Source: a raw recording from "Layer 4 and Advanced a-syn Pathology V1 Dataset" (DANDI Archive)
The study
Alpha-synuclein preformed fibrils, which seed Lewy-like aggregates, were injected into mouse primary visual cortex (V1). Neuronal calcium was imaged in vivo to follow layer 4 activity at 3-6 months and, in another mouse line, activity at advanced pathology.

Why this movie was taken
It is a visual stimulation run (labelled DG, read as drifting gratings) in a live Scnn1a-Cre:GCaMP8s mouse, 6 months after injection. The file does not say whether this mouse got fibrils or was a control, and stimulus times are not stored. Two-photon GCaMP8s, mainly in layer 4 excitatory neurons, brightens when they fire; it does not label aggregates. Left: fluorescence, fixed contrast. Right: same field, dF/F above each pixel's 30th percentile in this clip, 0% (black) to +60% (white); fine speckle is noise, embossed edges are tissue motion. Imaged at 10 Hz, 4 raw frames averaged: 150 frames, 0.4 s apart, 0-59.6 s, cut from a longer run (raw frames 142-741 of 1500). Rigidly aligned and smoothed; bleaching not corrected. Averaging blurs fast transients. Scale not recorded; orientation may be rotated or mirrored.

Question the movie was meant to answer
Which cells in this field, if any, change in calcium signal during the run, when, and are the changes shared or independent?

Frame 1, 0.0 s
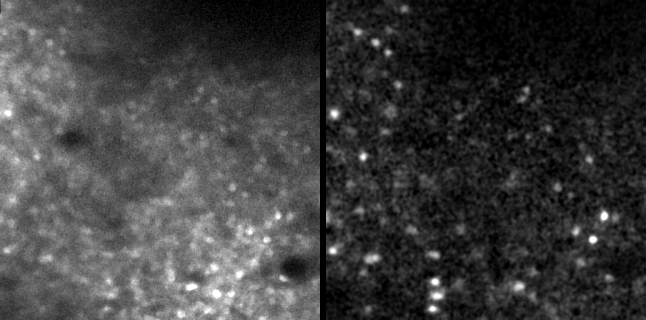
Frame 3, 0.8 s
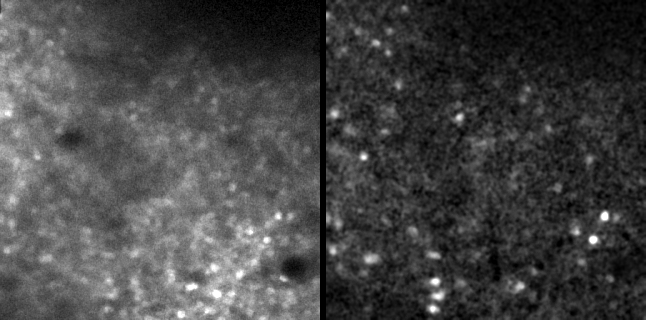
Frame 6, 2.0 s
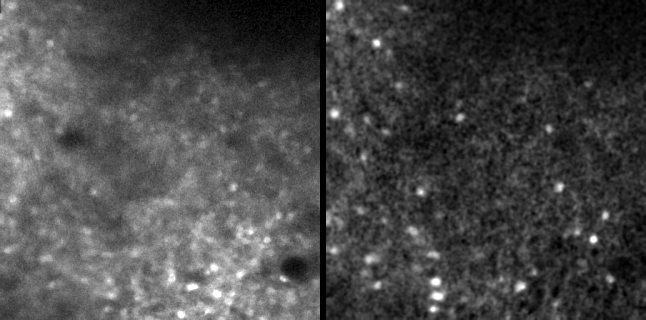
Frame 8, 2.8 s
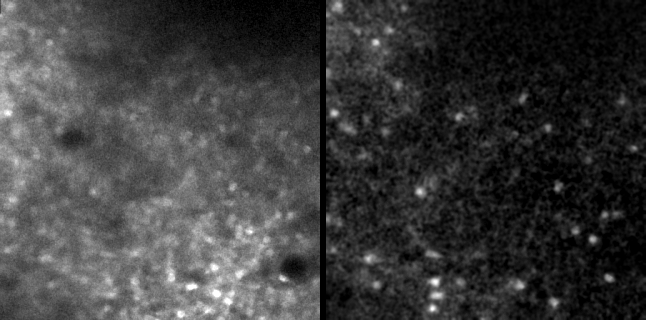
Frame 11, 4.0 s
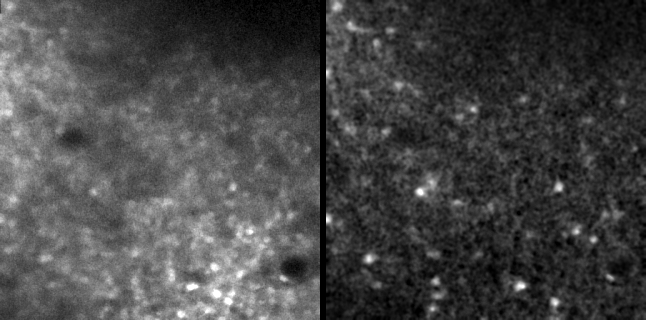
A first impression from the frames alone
A local cell group reassembles after about 24 s, then drops out cell by cell. Seen: in the kymograph, three somata stay bright together at 0-4 s, are near baseline for long stretches, and switch on again together near 23.6 s. The second epoch looks pulsed (about 24-26 s, then 27-29.6 s). A weak trace near 33 s shows at only two of the three positions. A fourth cell at the bottom of the row is active by itself around 16-18 s. Inference: the roughly 24 s gap is about six of the 4 s cycles described in the notes, and the later pulses fall near successive swings. This could be a tuned local ensemble re-excited by a repeated or opposite-direction grating, losing members as drive weakens, or a recurrently coupled group in a spontaneous replay. A fixed 24 s repeat would predict another epoch near 47-48 s, and only a faint trace appears at one position, so a simple repeating order is not supported. Established: local clustering of similar tuning in mouse V1 is weak, so a tight co-active row deserves a look.

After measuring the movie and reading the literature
Three neighbouring visual cortex cells fire together twice
Three neighbouring cells in mouse visual cortex were bright together when the clip began and brightened together again about 24 seconds later, but they later acted separately, and a local cluster like this is at most borderline unusual once the whole field is searched.

First, what cannot be known. There is no stimulus log, behaviour or injection group, and only 60 s of a 150 s run was available, so tuning, repeat responses and later membership are untested. The one locking test possible went against a stimulus-driven row: none of its four cells follows the field's 4 s rhythm.

The row is real. Four discrete cell bodies are bright when the clip opens and dim over about 7 s. Three of them, A, B and C, rise together again, with half-rises at 23.32-23.46 s, to 0.22, 0.44 and 0.39 above baseline. Motion is at most 0.35 px and static structure does not change at that moment. A cell lying between A and B fires at other times, so local optics are an unlikely cause. Averaging four raw frames could make onsets up to 0.4 s apart look simultaneous, but could not create the epochs. Excerpting hides the first onset.

The description needs narrowing. D joins the first epoch and is active from about 14-16 s to 29 s. Two cells to the right join the second epoch about a second late. At 27-29 s A pulses again while B and C mostly decline. A and C return weakly at 33 s, and A alone at 47 s. "Cell by cell" loss is one sequence in one clip.

Is it more than chance? B-C is the top pair of 11,026 over the whole clip and sixth after 8 s, but coupling is gone after 35 s. At 24 s, 5 of 12 rising cells lie in one small disc. Allowing for the search, p=0.056, and only 2 of 9 analysis settings fall below 0.05. None of four other movies passes at the main setting, although one from another mouse reaches 0.05 in 6 of 9 settings. Equally strong pairs lie far apart.

The field brightens every 4.0 s in 4 of 4 grating runs and not in the single spontaneous run; 53 of 149 cells here carry it, including the two late joiners. That fits the first reader's 4 s stimulus cycle. The three-cell rise near 23.4 s coincides with the field's rising phase, but it is one event, and the row's other rises scatter over the cycle.

Neighbours sharing responses within a mixed map are described for mouse V1, including weak vertical clustering in layer 4 and tuning similarity over about 38 µm. No source paper was found. The best reading is brief shared excitation of neighbouring layer 4 cells, cause untested, in an arrangement that may be accidental. Nothing here bears on alpha-synuclein.

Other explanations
These overlap: rival 1 concerns only the compact arrangement and may hold together with any of the others.

1. Chance compactness, picked out by eye and by a line drawn through it: about 60%. For: 7 of 9 settings of the familywise test are not significant; mean correlation barely depends on distance (0.054 at 10-20 px, 0.039 beyond 160 px); equally strong pairs lie 70-290 px apart. Against: B-C is the top pair of 11,026 over the whole clip; compact triplets 15 against 3.9 expected, p=0.016, partly from this same group; two settings reach 0.007 and 0.025.

2. Arousal or a spontaneous population event: about 30%. For: many ROIs peak in the first 6 s; distant cells at (132,117) and (10,114) follow C at r=0.84 and 0.80; row rises are not locked to the 4 s cycle. Against: the 23.6 s event is sparse and local. Behaviour cannot be tested.

3. Recurrent local assembly or replay: about 15%. For: onset within one frame; no 4 s locking. Against: coupling is lost after 35 s, D has its own epoch, A fires alone. Frames of 0.4 s cannot show coupling.

4. Focus motion, one structure moving, neuropil or optical spread: about 3%. For: B and G are about 8 px apart and alternate. Against: motion at most 0.35 px, quiet structure flat, and G between A and B runs opposite to B (r=-0.25).

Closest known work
NEAREST OPENED: PMC5078743 (passages). In mouse V1, similarly oriented cells cluster weakly within minicolumns, including in layer 4; noise correlation is higher within a minicolumn, not significantly so outside layer 2/3. Same: small groups of neighbours sharing responses among unlike cells. Differs: clustering along depth rather than in one plane, and tuning was measured. Left as new here: nothing beyond one more example, without tuning.

PMC4974656 (passages): weak spatial clustering of tuning, length constant about 38 µm. Differs: tuning from many experiments, not a time course.

PMC8376248 (passages): spontaneous and evoked V1 layer 2/3 ensembles, using circular-shift coactivity and followed across weeks. Same: recurring coactive groups. Differs: layer and time scale.

PMC8643497 (passages): striatal fibril seeding raises whisking-associated pairwise correlations in somatosensory layer 2/3, with no difference in stationary epochs. Differs: area, layer, injection site; this mouse's group is unknown.

PMC10774145 (abstract only, a check, not opened): photostimulated V1 ensembles activate similarly tuned cells within about 30 µm.

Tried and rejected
- Focus or motion: rejected.
- B sliding into G: unlikely. G is active mainly at 6-13 s and near 57 s, with no motion seen.
- A fixed 24 s repeat: near 47 s only A of the three fires; one test only.
- The row as phase-locked to the 4 s cycle: 0 of 4 cells.
- The 4 s rhythm as additive stray light: its absolute size varies about 12-fold between dark and bright areas (1.0 to 12.7), so uniform stray light does not explain it. A gain change in step with the stimulus is not excluded, since a vessel shows 6% too, though that can be scatter from nearby tissue.
- The same cell pattern in every epoch: pattern r 0.19 and 0.23.
- Averaging and excerpting: four-frame averaging cannot create two shared bright epochs but makes onsets up to 0.4 s apart look simultaneous. Cutting the clip hides the first onset and any later recurrence. The 30th-percentile baseline and the 0-60% display scale sharpen the look of on and off; the numbers here come from the left panel instead.

